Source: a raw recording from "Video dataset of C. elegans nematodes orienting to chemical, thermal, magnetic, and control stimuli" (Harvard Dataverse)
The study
The authors film groups of worms on agar in chemical, thermal or magnetic gradients and in matching controls, and track body centroids to compare migration strategies.

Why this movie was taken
It is one of several control assays for the chemotaxis and thermotaxis experiments, with no stimulus applied. Nominally 20-30 wild-type (N2) day-1 adults were placed together in a droplet at the centre of a 10 cm agar square; they can crawl away only once it is absorbed, at an unrecorded time. Single greyscale USB-microscope view, no fluorescent marker; worms are small bright curves. Only about the central 36 mm is seen, roughly 56 µm/pixel (inferred). 360 frames, 5 s apart, about 30 min (inferred from the preprint; no printed clock). Body undulations are not resolved; clumped worms merge, and worms may leave or re-enter the view. Background subtraction and dimming of static features also dim worms that stay put and leave dark halos around clumps. Fixed grid lines, scratches, dark dots or crosses are taken to be plate features, reflections or pen marks of unknown meaning.

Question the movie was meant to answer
Without an applied stimulus, how do worms released at the centre move over time, and is there any directional bias?

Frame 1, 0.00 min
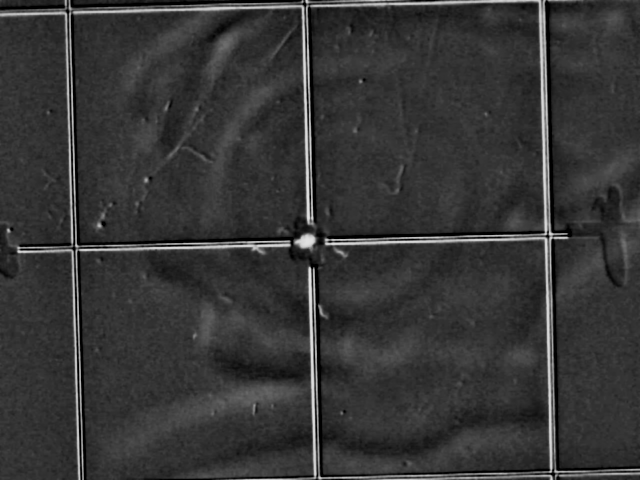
The system is a group of freely moving day-1 adult *C. elegans* hermaphrodites, each about a millimetre long. A worm crawls by passing dorsoventral bends along its body as motor neurons alternately contract opposing muscles, and surface tension presses it against the agar so the bends give grip. In other work, worms taken off food mix forward runs with reversals and sharp omega turns, and sensory neurons such as AWC and AFD bias that turning when odour or temperature changes along the path. Here no gradient is applied, so the experiment probes the baseline: how fast the worms disperse, and whether their headings favour any side.

Most of the group still seems to be held at the release point, where bodies merge into one bright clump that cannot be counted. The droplet's capillary film is probably still binding them, since worms thrash in liquid but gain little traction. Escape has already begun, though: at least three worm-sized curved bodies lie outside the clump, two on opposite flanks about 2–3 mm away and a third about 4 mm out on another side. A fainter streak farther out may be a fourth worm or a plate mark. One frame gives neither speed nor heading, and so few escapees cannot reveal a bias.

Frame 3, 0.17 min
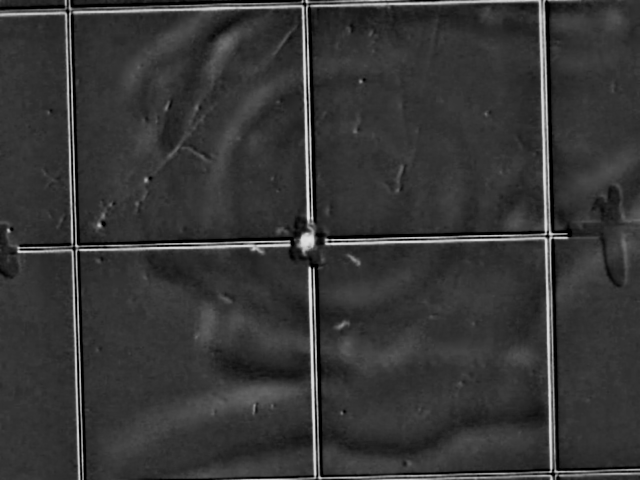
The two worms that broke free earliest are crawling away, while the rest of the group is still bound at the release point. The farther escapee covers roughly 1.7 mm along its path in 10 s. It first heads outward, then swings by close to a right angle and crosses sideways, its body axis rotating with its path. Steering this sharp without a gradient fits spontaneous reorientation in worms off food, though at this sampling a brief reversal or omega turn cannot be told from a tight forward curve. The nearer mover holds a straighter outward course at about half that speed.

The clump changes outline, and by the end a curved body protrudes from its edge without separating. Those worms are therefore active, and capillary binding and crowding probably limit their exit.

The third presumed escapee, on the opposite flank, did not move in these 10 s, so it is either a pausing worm or a plate mark. Two tracks cannot show a bias.

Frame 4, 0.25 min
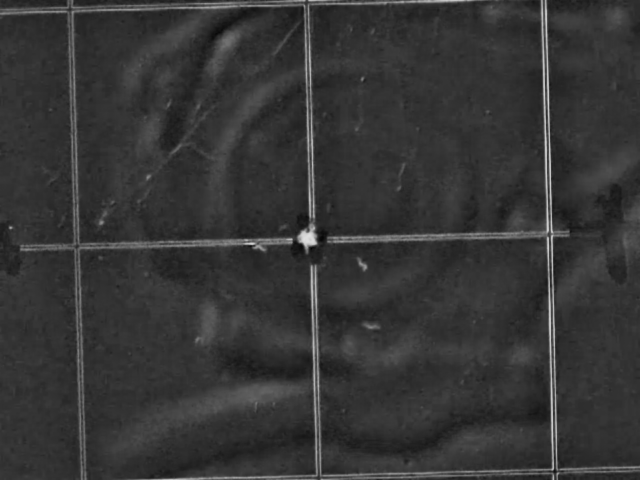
The farther escapee has finished reorienting and is now on a fast, directed run. It covers about 1.5 mm, more than a body length, in 5 s (roughly 300 µm/s), keeping its new sideways heading with its body aligned to the path. Forward command interneurons are probably sustaining uninterrupted bending waves. The nearer escapee advances only about 0.5 mm, still outward, and its body is more sharply bent. That could be a deep undulation or the start of a turn, which one frame cannot separate.

The doubtful third body on the opposite flank changes from a nearly straight streak to a bent shape while staying in place. This favours a live, slow or pausing worm over the plate mark I had suggested.

At the release point, a thin body now juts from one side of the clump and a loop persists on the opposite side, but none separates. The held worms are bending actively, so their confinement probably reflects capillary film and crowding rather than inactivity.

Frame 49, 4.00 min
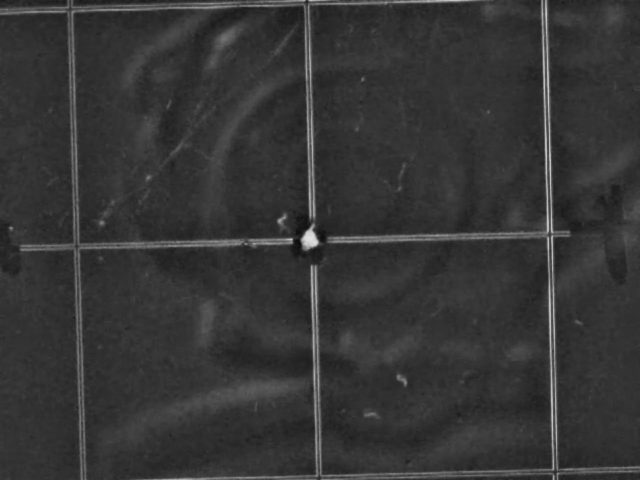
The few freed worms are now roaming, while most of the group is still held at the release point. One worm, the earlier nearer escapee, keeps drawing away, turning back briefly midway. It ends about 16 mm out, a net advance of roughly 13 mm in 3.75 min. Two others loop sideways and back, finishing about 9–10 mm out. Their paths come close enough that identities may swap. One is the earlier fast runner; the other probably traces back to a small body already about 8 mm out that set off in the first half minute. The faint streak nearer in, about 5.5 mm out, has stayed fixed and is a plate mark. Such looping without a gradient fits the reorientation-rich local search described in worms recently taken off food (PMC4358340).

The clump reshapes, opens into loops and compacts again, so its worms are active but still confined. In the last 20 s one worm pulls free of the clump's edge and now lies bent about 2 mm away, so escape continues one animal at a time. The slow body on the opposite flank shifted along a plate line at about 2 min and was then lost from view.

The three rovers share one side, but so few tracks cannot establish a bias.

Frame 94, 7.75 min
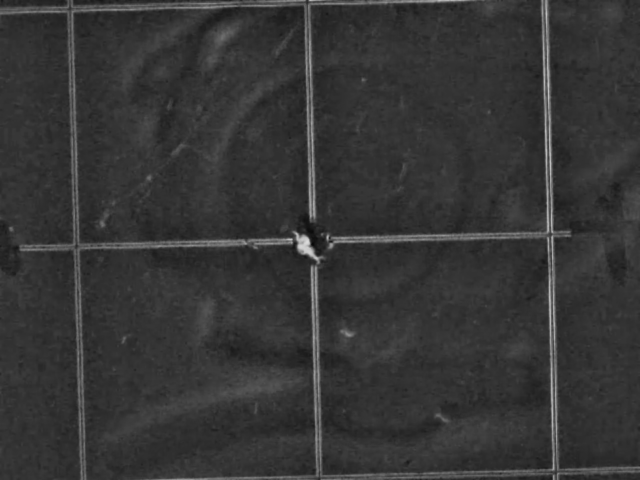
The worms at the release point are still mostly held together, and freed worms roam and return rather than steadily disperse. By 4.67 min two worms had moved 4–5 mm out on the side opposite the earlier rovers. One of them turned back, circled 2–3 mm from the clump and rejoined it at about 6.2 min. The other went on to about 15 mm on another flank, looped there and now heads inward. A further body left at about 7.3 min and was back against the clump within half a minute, so separation at this stage is easily undone. The clump now stretches and loosens, with bodies jutting from both ends and a curved body lying about 1 mm away. Loss of the droplet's film is probably restoring traction, though collective pushing could also reshape it.

One rover turns back, from about 12 mm out to 5–6 mm, covering most of that in a fast run near 190 µm/s. Without a gradient to correct headings, spontaneous turns can undo outward progress. The farthest worm reached about 19 mm by 5.1 min, at the border of the view, and then left it.

Exits on several sides weaken the earlier one-sided impression, but tracks remain too few to test bias.

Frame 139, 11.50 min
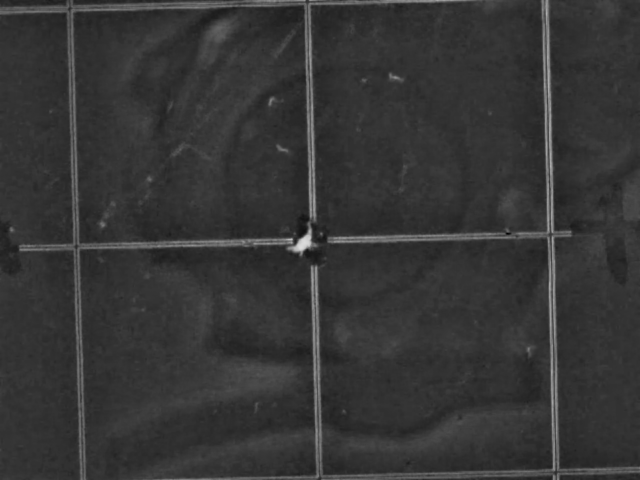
The worms are leaving the release point faster, though some go straight back. The rover that had turned inward keeps coming and re-enters the clump at about 8.3 min, its last approach near 200 µm/s. From about 8.2 min bodies separate or jut from several edges. Of two new escapees circling about 4 mm out, one loops back into the clump by 8.8 min. The other lingers, then runs about 8 mm in 40 s (near 200 µm/s) and lies 13 mm out on an adjacent flank by 10.25 min. The densely merged core looks smaller, with bodies protruding at several ends, which fits restored traction, although tighter overlap would also shrink it.

At 10.25 min three worms lie 6–9 mm out on the side opposite the early rovers, and three of the four clearest free worms are there now, 5–11 mm out. This argues against one fixed preferred direction. The three seen at 10.25 min had left one at a time, at about 8.2, 9.5 and 9.7 min, and the first came off a different edge. They therefore did not share an exit, and separate, meandering paths happened to bring them to the same side. Other free worms lie on two further flanks, one hidden at times along a plate line, and the worm that had been heading in from 12 mm turned round and left the view.

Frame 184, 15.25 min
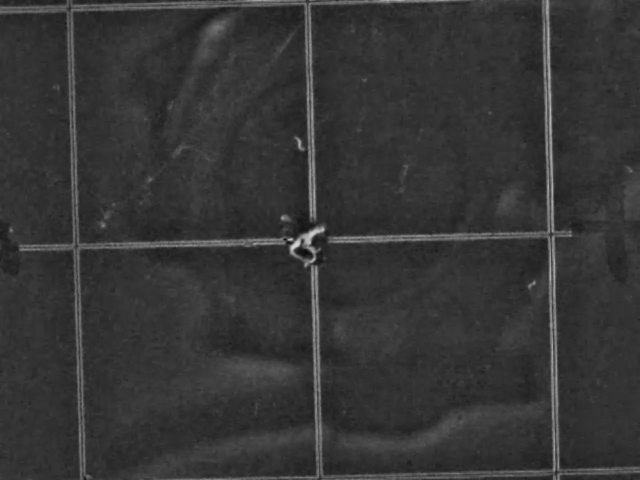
Worms now break away from the release point on most sides, but traffic runs both ways, so the group disperses slowly. By 12.17 min about six free worms lay 4–11 mm out, spread over several flanks, so no side stays favoured for long. From 12.75 min bodies repeatedly separate beside the clump. At 14.67 min three lie within roughly 3 mm on one side, yet 35 s later none is identifiable there. At typical crawling speeds they could hardly have left view, so some probably rejoined.

A worm about 18 mm away at 14.00 min zigzags: it crawls in to 13.6 mm, turns out again to nearly 17 mm, then in to 13 mm. It covers about 16 mm of path in 75 s (near 210 µm/s), so its slow net approach, near 70 µm/s, comes from turning rather than sluggish crawling. Another approaches from about 7 to 5.5 mm. Without a gradient, undirected turning can send worms back.

The clump has opened into a ring of linked bodies, and its densely merged area is roughly half what it was early on, so the worms overlap less, whether or not they are fewer. N2 worms are mainly solitary in other work (PMC5730589), so residual film or contact, rather than social attraction, probably holds them.

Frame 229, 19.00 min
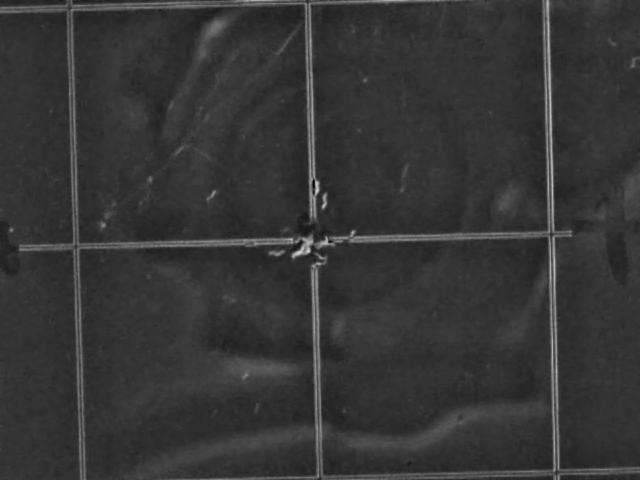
The group at the release point is loosening into separately crawling worms, released on all sides. The ring had compacted again by 15.84 min, so its opening was brief. Bodies then radiate repeatedly, and by 19.00 min the clump has partly split, with individual bent bodies on four sides within about 3 mm. Fading capillary film is probably restoring traction, though contact may still hold the core.

The zigzagging worm keeps coming, swinging out and in again several times, and re-enters the release point at about 18.1 min. It travels roughly 36 mm of path (near 210 µm/s) for about 10 mm of net approach, so a worm can wander from 18 mm out all the way back. Conversely, one worm runs from 5 to 12 to 21 mm out between 17.75 and 19.00 min, near 200 µm/s. The two crawl equally fast, so how often and how sharply they turn, not speed, decides whether they disperse.

At 17.75 min all five clear free worms shared one side, but one of them was this returning worm, so the grouping mixes an arrival with departures. By 19.00 min free worms lie on several sides. This suggests turnover rather than a fixed bias.

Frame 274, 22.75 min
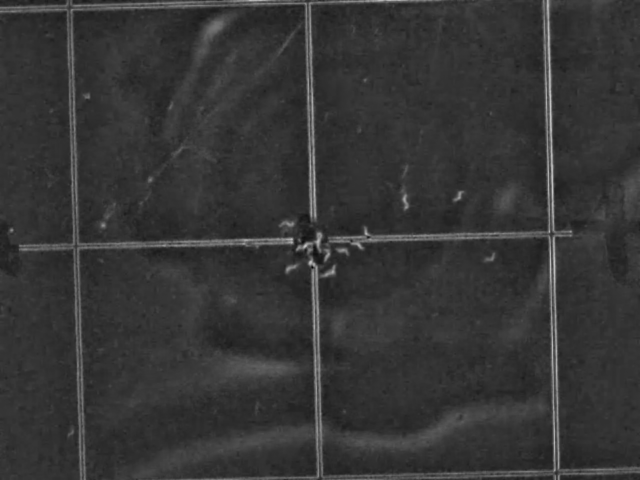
The aggregate at the release point is coming apart into individually crawling worms. What was a dense mass at 19.00 min is now a loose, gapped cluster of several bodies, with at least five others clearly separate around it within about 3 mm. Spacing this open suggests the droplet's film no longer binds most of them, so each can grip the agar. Contact or frequent turning may keep the rest close.

The free worms bunch on one flank and then another. At 20.84 min about four lay on one flank; two of these went on beyond 12 mm, while another swung round to the opposite flank, reached 9 mm and turned back. By 22.17 min four or five lay on that opposite flank. There outgoing and incoming worms pass each other: as the turned-back worm crawls in to within about 3 mm, another runs from about 3.5 to 10 mm in 35 s (near 200 µm/s), a sustained forward run. Such counterflow means a crowded flank need not be a preferred heading, and the swap within about 80 s adds to the evidence against a fixed bias.

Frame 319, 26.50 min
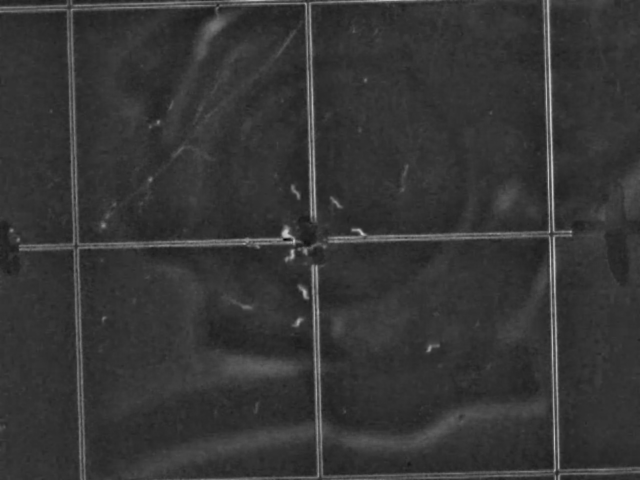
The worms now leave the release point nearly empty at times, so almost all of them can crawl separately. Several bodies overlapped there at 23.34 min, but from 25.25 min they lay mainly around its edges. Bodies stretched across it again at about 26.3 min, and now the core holds only faint strands that could be dimmed still worms or subtraction residue. This fits loss of the film, with each worm now able to grip the agar. One compact bright body remains about 1.5 mm away, perhaps worms in contact or one tightly coiled.

Freedom has not produced uniform outward travel. About six other worms linger 2–5 mm out on several flanks, probably held near by frequent turning. One runs from about 2 to 9 mm in 40 s (near 170 µm/s), while a worm that had been 5 mm out on the same side turns back to 3 mm. Of three worms 5–6.5 mm out on another flank at 25.25 min, one went on to about 10 mm and two crawled back to the release point within about 35 s.

Fewer worms are visible than were nominally released, so many have probably left view. The clear survivors lie on several sides, giving no sign of a consistent bias, but departed worms' headings are missing.

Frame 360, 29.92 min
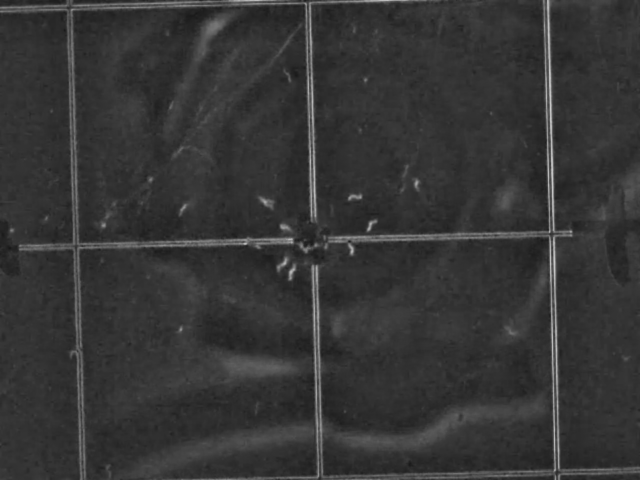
The worms finish the movie scattered on every side of the release point, but they have not left it behind. Bodies overlapped there repeatedly between 27.09 and 29.34 min, so even with worms separating readily, some stay or return. One worm crawled in from about 16 mm out at 26.6 min to 4 mm by 28.3 min. Frequent turning and contact probably contribute, and residual moisture or food traces may too.

Free worms still bunch and then spread. Nearly all clear ones lay on one flank at 27.09 min, yet by 29.92 min about seven surround the centre within 4 mm, with about as many roughly 7–17 mm out. Exchange runs in both directions: from about 28.8 min one of two worms 11–13 mm out crawled in to within about 5 mm, while another left from about 3 mm and ran to 12 mm in 65 s (near 150 µm/s net).

The repeatedly changing side fits undirected local search with occasional long runs, and gives no visible sign of a consistent bias. A weak bias remains possible, since identities are uncertain and worms that left are uncounted.

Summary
Adult worms crawl by passing dorsoventral bends along bodies pressed to the agar by surface tension. Other work shows that worms off food mix forward runs with reversals and turns, and that sensory neurons bias this turning in gradients. Here no gradient was applied.

At 0.00 min most of the group formed one clump, probably bound by the droplet's film, with a few worms already free. One soon ran at about 300 µm/s. Until about 8 min escapes were few, and freed worms looped, and one came all the way back to the clump, as others moved outward. From about 8.2 min bodies separated from several edges. The densely merged core shrank from then on, to about half by 15 min and almost nothing by 22.75 min, when it had become a loose cluster of individually bent worms. The release point looked nearly empty at 26.50 min, but bodies overlapped there again until 29.34 min. At 29.92 min about seven worms surrounded the centre within 4 mm, and about as many lay 7–17 mm out. The group therefore dispersed slowly: probably the film delayed release, and turning then offset many runs.

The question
The movie answers this partly. It shows how the worms move fairly clearly: they leave at staggered times, crawl at typically 110–230 µm/s, and turn back often. One returned from 18 mm out to the release point (14.00 to 18.1 min). Roughly 40 outward and 28 inward crossings of a ring 5 mm from the centre were counted, so much of the traffic is counterflow.

No consistent directional bias is visible. Outward crossings occur in all four quadrants (6 to 14 each) and do not differ detectably from an even spread. The same count in one thermal-gradient movie of this dataset is strongly one-sided, so a large bias would have shown. A weak bias cannot be excluded: single worms cross more than once, identities are uncertain and departed worms are uncounted. Another control plate looked mildly one-sided on few crossings, so one plate cannot separate chance from a local effect. Tracked headings from replicate plates are needed.

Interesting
First, free worms repeatedly appear bunched on one side, which changes within minutes (20.84 to 22.17 min). They need not have left together: the three sharing a side at 10.25 min left separately, and other groups mixed outgoing and incoming worms. Successive outward crossings were no more alike in direction than shuffled ones. Chance meeting of meandering paths is therefore enough; contact or trail following remains possible. Confidence in a real clustering is low. Test by comparing worms released together and singly.

Second, worms linger at or return to the release point after they can separate. Residual moisture, food traces or undirected turning could explain this, and secreted signals that attract hermaphrodites are known (PMC3254649). In two other control plates a dense clump lasted to the end, so release timing varies between plates. Confidence is high for returns, low for attraction. Test with washed worms, a droplet without worms, and random-walk simulations.

Third, worms that disperse and worms that return crawl at similar speed, near 200 µm/s; slow net travel came from zigzagging. Differences in turning could mean local and global search states (PMC4358340), but other work finds that only about half of worms show a clear switch and that chance can mimic it (PMC12310198). Confidence is moderate for similar speed, low for states. Test with high-resolution tracking of singly released worms, timed from food removal.

